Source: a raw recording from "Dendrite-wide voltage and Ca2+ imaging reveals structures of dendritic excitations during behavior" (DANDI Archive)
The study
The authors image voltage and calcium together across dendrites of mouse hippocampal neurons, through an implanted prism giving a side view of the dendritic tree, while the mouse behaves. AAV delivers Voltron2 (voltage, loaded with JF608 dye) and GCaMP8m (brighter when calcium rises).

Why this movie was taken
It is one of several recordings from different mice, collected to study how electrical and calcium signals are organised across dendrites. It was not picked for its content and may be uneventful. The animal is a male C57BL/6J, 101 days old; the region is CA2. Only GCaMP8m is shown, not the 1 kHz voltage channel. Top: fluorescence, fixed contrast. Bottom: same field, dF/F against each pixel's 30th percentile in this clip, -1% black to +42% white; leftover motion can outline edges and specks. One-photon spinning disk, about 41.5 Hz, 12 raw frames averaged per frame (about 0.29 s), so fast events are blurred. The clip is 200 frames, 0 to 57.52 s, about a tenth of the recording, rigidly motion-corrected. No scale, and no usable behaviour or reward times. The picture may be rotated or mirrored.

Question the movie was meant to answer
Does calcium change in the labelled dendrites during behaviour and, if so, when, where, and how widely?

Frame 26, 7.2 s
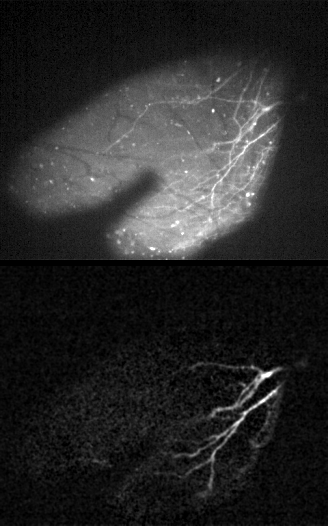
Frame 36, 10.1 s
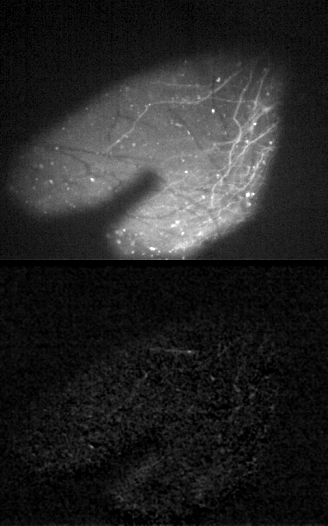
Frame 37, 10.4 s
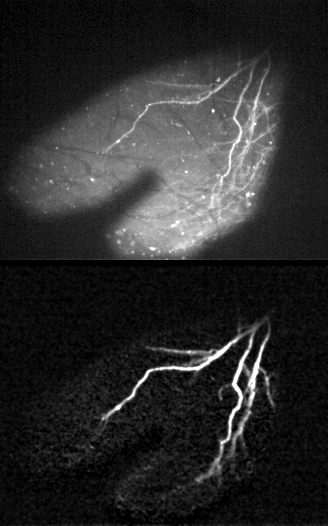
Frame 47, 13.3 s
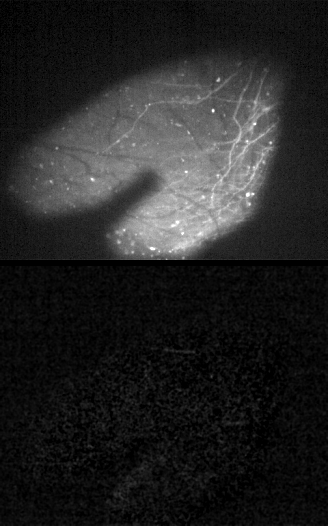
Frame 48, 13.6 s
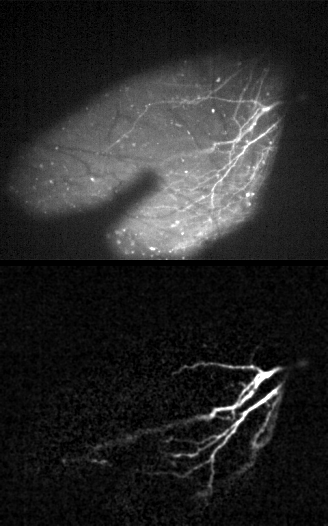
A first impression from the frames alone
The same short dendritic stretch gains calcium before one burst of its tree, then again without a burst. Frames: the stretch rises at 9.8 and 10.1 s (to about 5%) while its parent branches are near baseline, and the whole arbor saturates at 10.4 s. The same stretch rises to about 2% at 13.0-13.3 s and its tree stays dark. A very faint streak at about the same place may also appear at 14.7 s. Established: synaptic clusters, NMDA spikes or local sodium spikes can load one branch, and in CA2 slices distal input drives output through dendritic sodium spikes (PMC4270080). Inference: this may be a repeatedly active input site that sometimes precedes somatic output. An overlapping process of another cell, or chance timing before 10.4 s, remains possible.

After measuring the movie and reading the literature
Part of one dendrite lights up alone twice
In one awake mouse, the outer part of one thin dendrite in hippocampal area CA2 (or a fibre lying on it) gained calcium twice in 57 seconds while the rest of its tree stayed near baseline, once about half a second before the whole tree fired and once with no firing of that tree for over eight seconds.

The tests that would settle the cause cannot be run here: the 1 kHz voltage, full-rate calcium, depth and the rest of the recording are not available. What follows is one branch of one tree, two episodes, in 1 of 6 clips.

The three-branch arbor usually fires as a unit (frames 37, 77, 100, 119, 128, 175). Its thin upper daughter twice rises without it. At 9.8 and 10.1 s (frames 35, 36) it reaches 4.5 and 5.6% while the tree averages -0.2 and 1.1%; the tree fires at 10.4 s. At 13.0 and 13.3 s (frames 46, 47) it reaches 3.1 and 3.4% with the tree at 0.4 and 0.0%, and the tree stays quiet until frame 77. Frame 36 may already contain the start of the burst, so frames 35, 46 and 47 carry the claim. Away from whole-tree events, all three segments of this daughter pass z 4 and none of six control segments does. The rises are in raw fluorescence after a motion fit.

In weak whole-tree events the main branches reach 10-12.5% and this stretch about 2.5%, so hidden weak firing does not explain the local rises. The active part is not just mid-length: toward the tip, frames 36 and 46-47 follow the burst profile. On the parent side the signal drops at x 197-204 in both panels, but the next few pixels do not show the deficit and one weak tree event shows part of it. The boundary is suggestive only.

The likeliest reading, about 60%, is local calcium entry in the outer part of this dendrite. Mechanism is untested. The main rival, about a third, is another cell's fibre projected onto it. Projection without depth could produce exactly this. The second episode sits 0.4 px off axis, but so do the tree's own weak events; in another mouse a separate fibre lights alone. Averaging 12 frames cannot create the rises but blurs order near frame 36. Display clipping limits burst values in the main branches, not the local ones. The clip is a tenth of the recording, so recurrence is unknown.

A role in driving output is not supported: one of six tree events was preceded by a local rise, and random shifts match that in 6-23% of cases. The 14.7 s streak is mainly another process.

No case was verified in five other movies, with a search that misses the second episode. The source paper was not readable. The nearest paper opened, in CA3, rarely detected events confined to one short branch segment. What is left as new is one CA2 candidate.

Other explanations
1. Another cell's dendrite or axon superimposed on the daughter, about 33%. For: one-photon projection without depth; other processes cross here (frames 48, 52); abrupt end near a bright baseline spot at x 197; -0.4 +/- 0.15 px offset in episode 2; isolated separate fibre in C022. Against: zero offset in episode 1; weak tree events 77+128 show the same -0.4 px, so the offset does not discriminate; tip profile matches the burst profile in 36 and 46-47.
2. Weak whole-tree firing seen only here, about 4%. Against: weak tree events light the tree four to five times more than the stretch. Frame 36 alone may be partly this.
3. Motion, focus or noise, about 3%. Against: motion fit predicts 0.05-0.07 of 1.25-2.15 raw units; local displacement at most 0.13 px in event frames; 0 of 6 control segments. For: slight edge brightening in 33 and 35.
4. For the lead before 10.4 s: coincidence. Circular shifts give at least one such lead in 6, 12 or 23% of cases for windows of 1, 2 or 4 frames. Not excluded.

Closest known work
Nearest: PMC13475495 (passages opened), CA3 pyramidal cells in navigating mice, two-photon GCaMP8s. Same: distal apical calcium events with weak or no somatic signal, often followed by raised activity. Differs: CA3; events usually spread over part of the tree; activity confined to a single short branch segment rarely detected. Left as new: one CA2 candidate, two episodes, same place.
PMC4270080 (passages opened): CA2 slices; dendritic sodium spikes enable distal input to drive output; awake occurrence left open. Differs: in vitro electrophysiology.
PMC9640570 (passages opened): local hot-spot dendritic spikes in awake parvalbumin interneurons, ripple-linked.
PMC6664352 (passages opened): review; apparent branch-specific signals may be global events that did not invade all branches.
PMC4289090 (Sheffield and Dombeck, CA1): not available; known only from its citation in a check.

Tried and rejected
Motion and edge drift: too small. Weak whole-tree event: rejected for 35, 46 and 47 by the 77/128 comparison, not fully for 36. 14.7 s as a third repeat: mostly another oblique process. Lateral offset as proof of another neurite: does not discriminate. Random-ROI null as strong evidence: too lenient. My pooled proximal cut-off of z -5.8: toned down after splitting by frame, panel and neighbouring bin. Restriction to mid-length: not upheld toward the tip. Local rise as regular herald: absent before 5 of 6 tree events. Detector at z 6 missed the known streak; at 4.5 it finds only the first episode.

